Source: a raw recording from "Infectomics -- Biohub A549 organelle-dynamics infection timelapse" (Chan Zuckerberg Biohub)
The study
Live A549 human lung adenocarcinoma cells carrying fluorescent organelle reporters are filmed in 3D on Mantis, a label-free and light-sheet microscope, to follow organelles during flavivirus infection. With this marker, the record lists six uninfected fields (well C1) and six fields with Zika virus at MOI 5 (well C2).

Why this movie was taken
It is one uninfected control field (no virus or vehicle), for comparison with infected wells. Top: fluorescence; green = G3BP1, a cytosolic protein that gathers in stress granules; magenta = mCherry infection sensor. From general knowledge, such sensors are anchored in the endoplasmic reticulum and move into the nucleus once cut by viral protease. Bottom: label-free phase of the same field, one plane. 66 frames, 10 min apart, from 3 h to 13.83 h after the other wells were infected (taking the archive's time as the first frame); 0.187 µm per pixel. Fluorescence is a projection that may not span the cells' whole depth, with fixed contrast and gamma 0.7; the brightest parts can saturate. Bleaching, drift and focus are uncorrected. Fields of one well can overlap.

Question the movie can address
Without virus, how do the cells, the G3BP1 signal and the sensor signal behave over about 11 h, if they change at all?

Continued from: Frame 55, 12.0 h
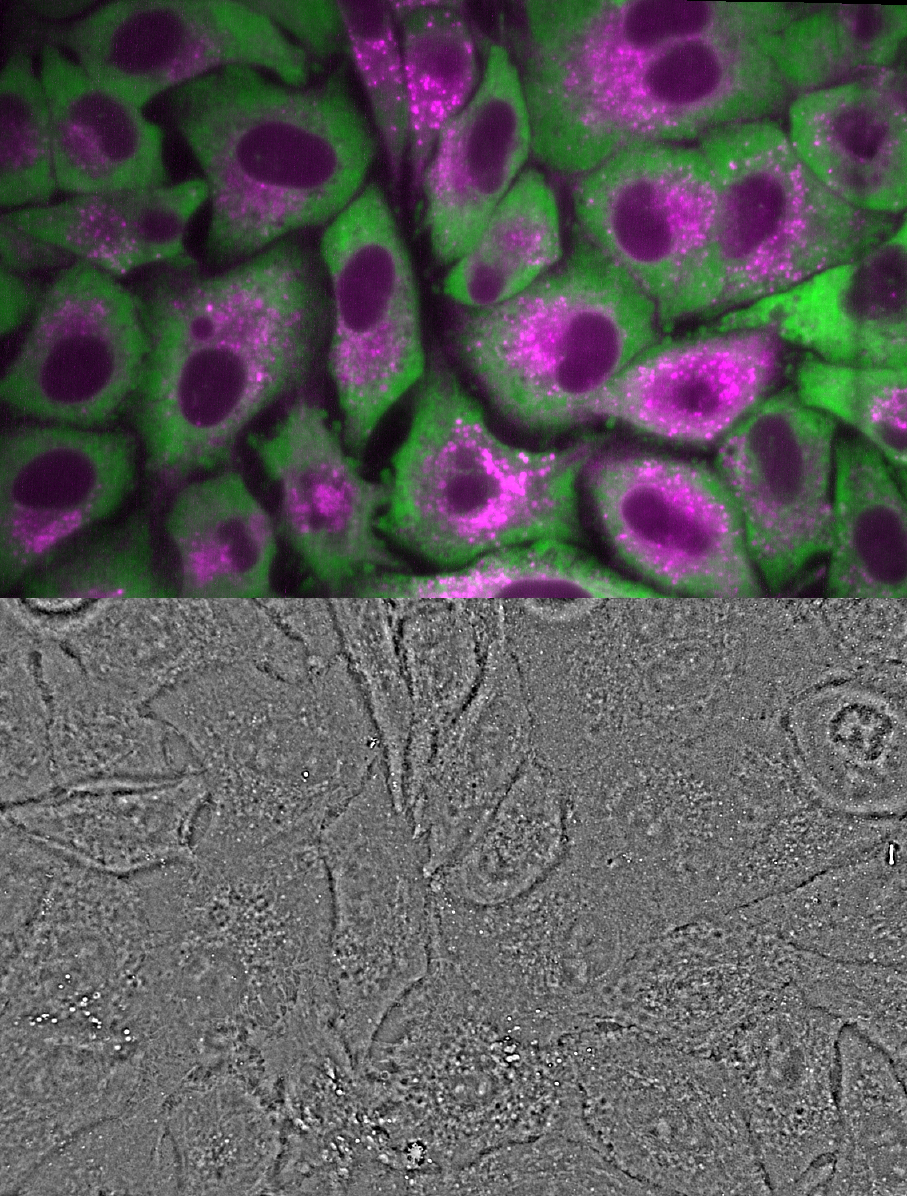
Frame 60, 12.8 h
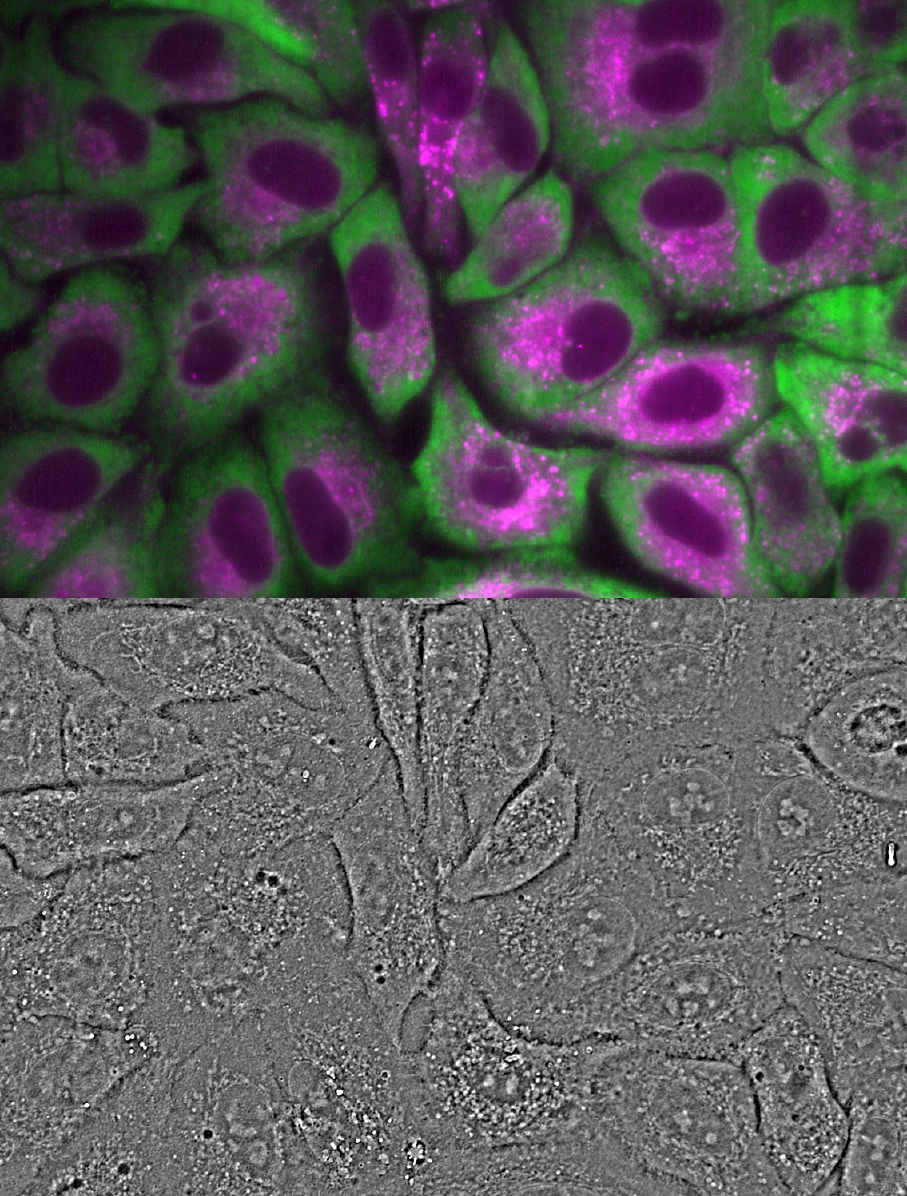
The newest uninfected daughters, below the former gap, go from small compact cells to flat interphase ones. By 12.2 h one already has a clear oval, G3BP1-free nucleus; by 12.8 h the sisters lie side by side with large, elongated nuclei, and the right one's sensor puncta mass beside its nucleus. This fits rapid envelope resealing, then slower import-driven nuclear growth and respreading: one nucleus grows from about 80 to 130 µm² over the last 40 minutes. No new cell clearly divides.

The upper beaded sister's nucleus is crossed by puncta until 12.5 h, then shows as a smooth, sensor-poor oval from 12.7 h. That supports overlying vesicles rather than nuclear import, although a focus shift, seen as sharper nucleoli, may contribute to this clearing.

A narrow cell between neighbours shifts its nucleus about 6 µm downward, puncta ahead. At the right edge, a cell comes into view with a lobed or fragmented nucleus, so nuclear irregularity occurs here without virus. The rounded upper-right cell stays undivided around a nucleus that still excludes G3BP1, so it is not in mitosis. G3BP1 remains diffuse.

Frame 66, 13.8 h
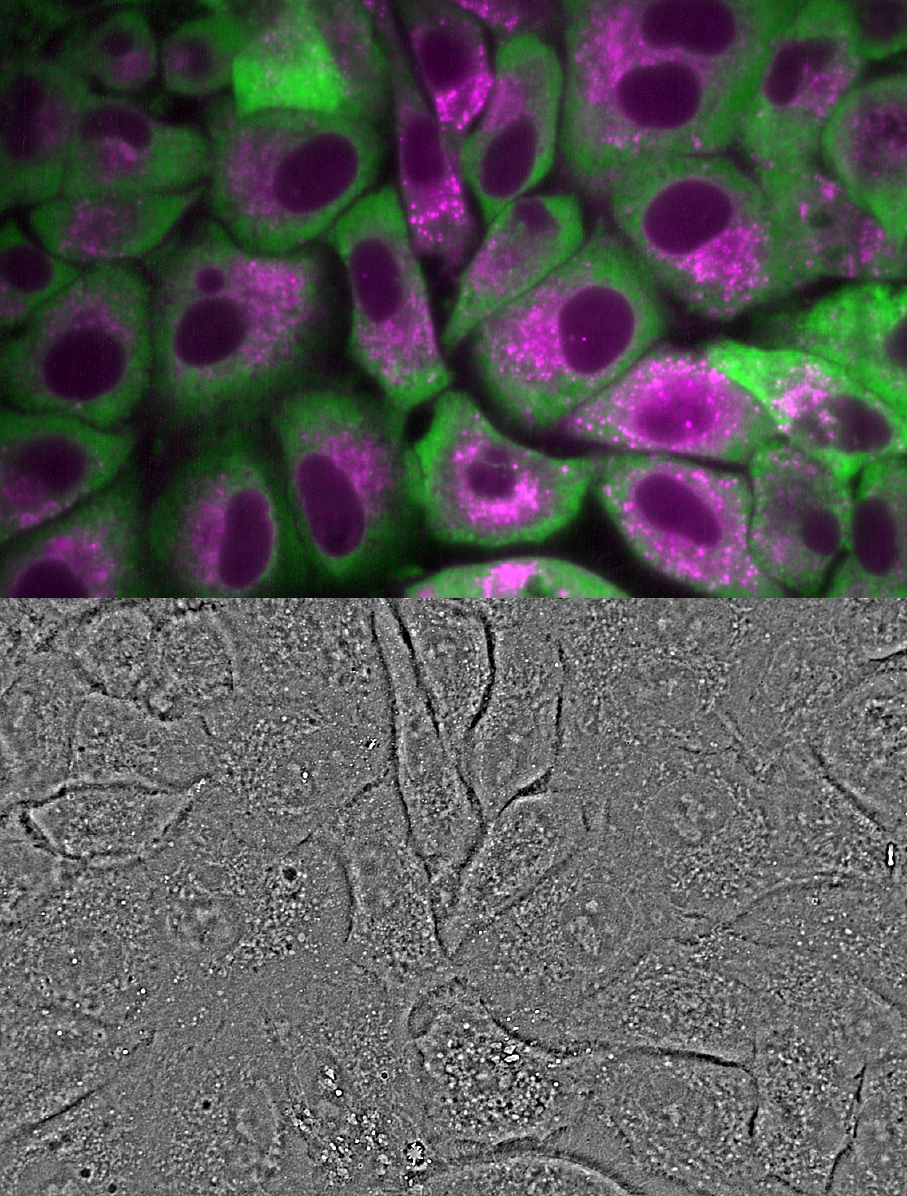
The uninfected cells end as they have behaved throughout: dividing, sliding past one another and keeping both reporters at baseline. In the upper left, a cell still spread at 13.5 h rounds by 13.7 h with its sensor in two clusters, and at 13.8 h two small cells with G3BP1-poor nuclei lie there, fitting another rapid mitosis. At the right, an oval nucleus present at 13.7 h is lost by 13.8 h: G3BP1 fills most of its area around two small dark patches, and its nucleolus disappears in the label-free view. Mitotic entry could explain this, but the cell has not clearly rounded, so overlap by a neighbour or a focus change remains possible.

Between the narrow cells, one nucleus travels about 20 µm down past the other, while a G3BP1-bright cell entering from the upper edge spreads a broad, sharp-edged sheet among its neighbours. The suspected micronucleus now stands clear of the main nucleus, favouring that reading over a lobe.

Puncta cover the upper beaded sister's nucleus again, so its earlier clearing was reversible, consistent with vesicles shifting above it. The rounded upper-right cell flattens without dividing or fragmenting, which argues against early death. G3BP1 forms no clear granules, even where brightest.

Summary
Uninfected A549 cells use cycles of protrusion, adhesion and contraction to move, and they divide as they fill open substrate. From 3 to 5 h, cells bordering the gap ruffled, retracted and repolarized, some carrying their nuclei 12 to 15 µm within 20 to 40 minutes. Mitosis began at 4.3 h and became prominent from 5.3 h: by 13.8 h I saw twelve divisions yielding visible pairs and three probable ones with a daughter out of view, most between 5.3 and 9.2 h. Cells rounded, lost their G3BP1-free nuclear boundary, split and respread, often within 20 to 40 minutes. Daughters rebuilt nuclei that were often lobed around sensor vesicles at first, then smoothed as they grew. By 10.7 h the gap was nearly closed, and crowded cells still slid past one another and divided.

G3BP1 stayed mainly cytosolic, entering the former nuclear area only in mitosis. Sensor stayed largely in juxtanuclear puncta, probably lysosome-related, that divided between daughters.

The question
Partly answered. Without virus, the cells remained motile and proliferative for about 11 h. G3BP1 formed no clear stress granules, including through mitoses (7.2 h), and no interphase cell clearly shifted sensor from cytoplasm to nucleus (3.0, 10.2 and 13.8 h). In nearly all measured nuclei free of overlying puncta, sensor stayed between about 0.4 and 1.1 of the surrounding cytoplasm's level; in one infected field of the same plate, some nuclei exceeded twice it from about 8 h. The beaded family's nuclei held about half their cytoplasm's sensor before and after division, and looked brighter only when puncta crossed them (upper sister 7.2 and 13.8 h, lower 8.5 h).

By 13.8 h, G3BP1 looks dimmer in many cells and juxtanuclear sensor more prominent. Expression, flattening, bleaching and focus cannot be separated here, and the sensor background itself steps down at 5.3 h and up at 8.3 h. Small granules or weak cleavage could escape this projection, and one field cannot represent the whole well.

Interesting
Sensor vesicles gather in two clusters flanking the chromosomes, and each daughter receives a share (7.2 h). They are probably carried on microtubules toward spindle poles, which would spread undegraded mCherry through a lineage. I am confident of the pattern, less of its cause. Lysosome and centrosome markers, with brief dynein inhibition, would test it.

A beaded margin and high sensor signal precede division in one cell and reappear in both daughters (4.3, 7.2 h), before the beads mostly fade. This could be an inherited cortical or expression state; with one family, I am only moderately sure. Lineage tracking with actin and membrane markers could show whether they are blebs and correlate with sensor level.

Small G3BP1-free bodies beside nuclei suggest division errors; one appeared within about 30 minutes of a mitosis whose sister was probably out of frame (9.7 h). At the upper edge, two nuclei that came together within an hour of a probable division still shared one apparent cytoplasm over six hours later (7.2, 10.2, 13.8 h), which fits late failure of cleavage or closely pressed sisters. DNA, lamin and membrane labels would distinguish these, and give a background rate for infected wells.

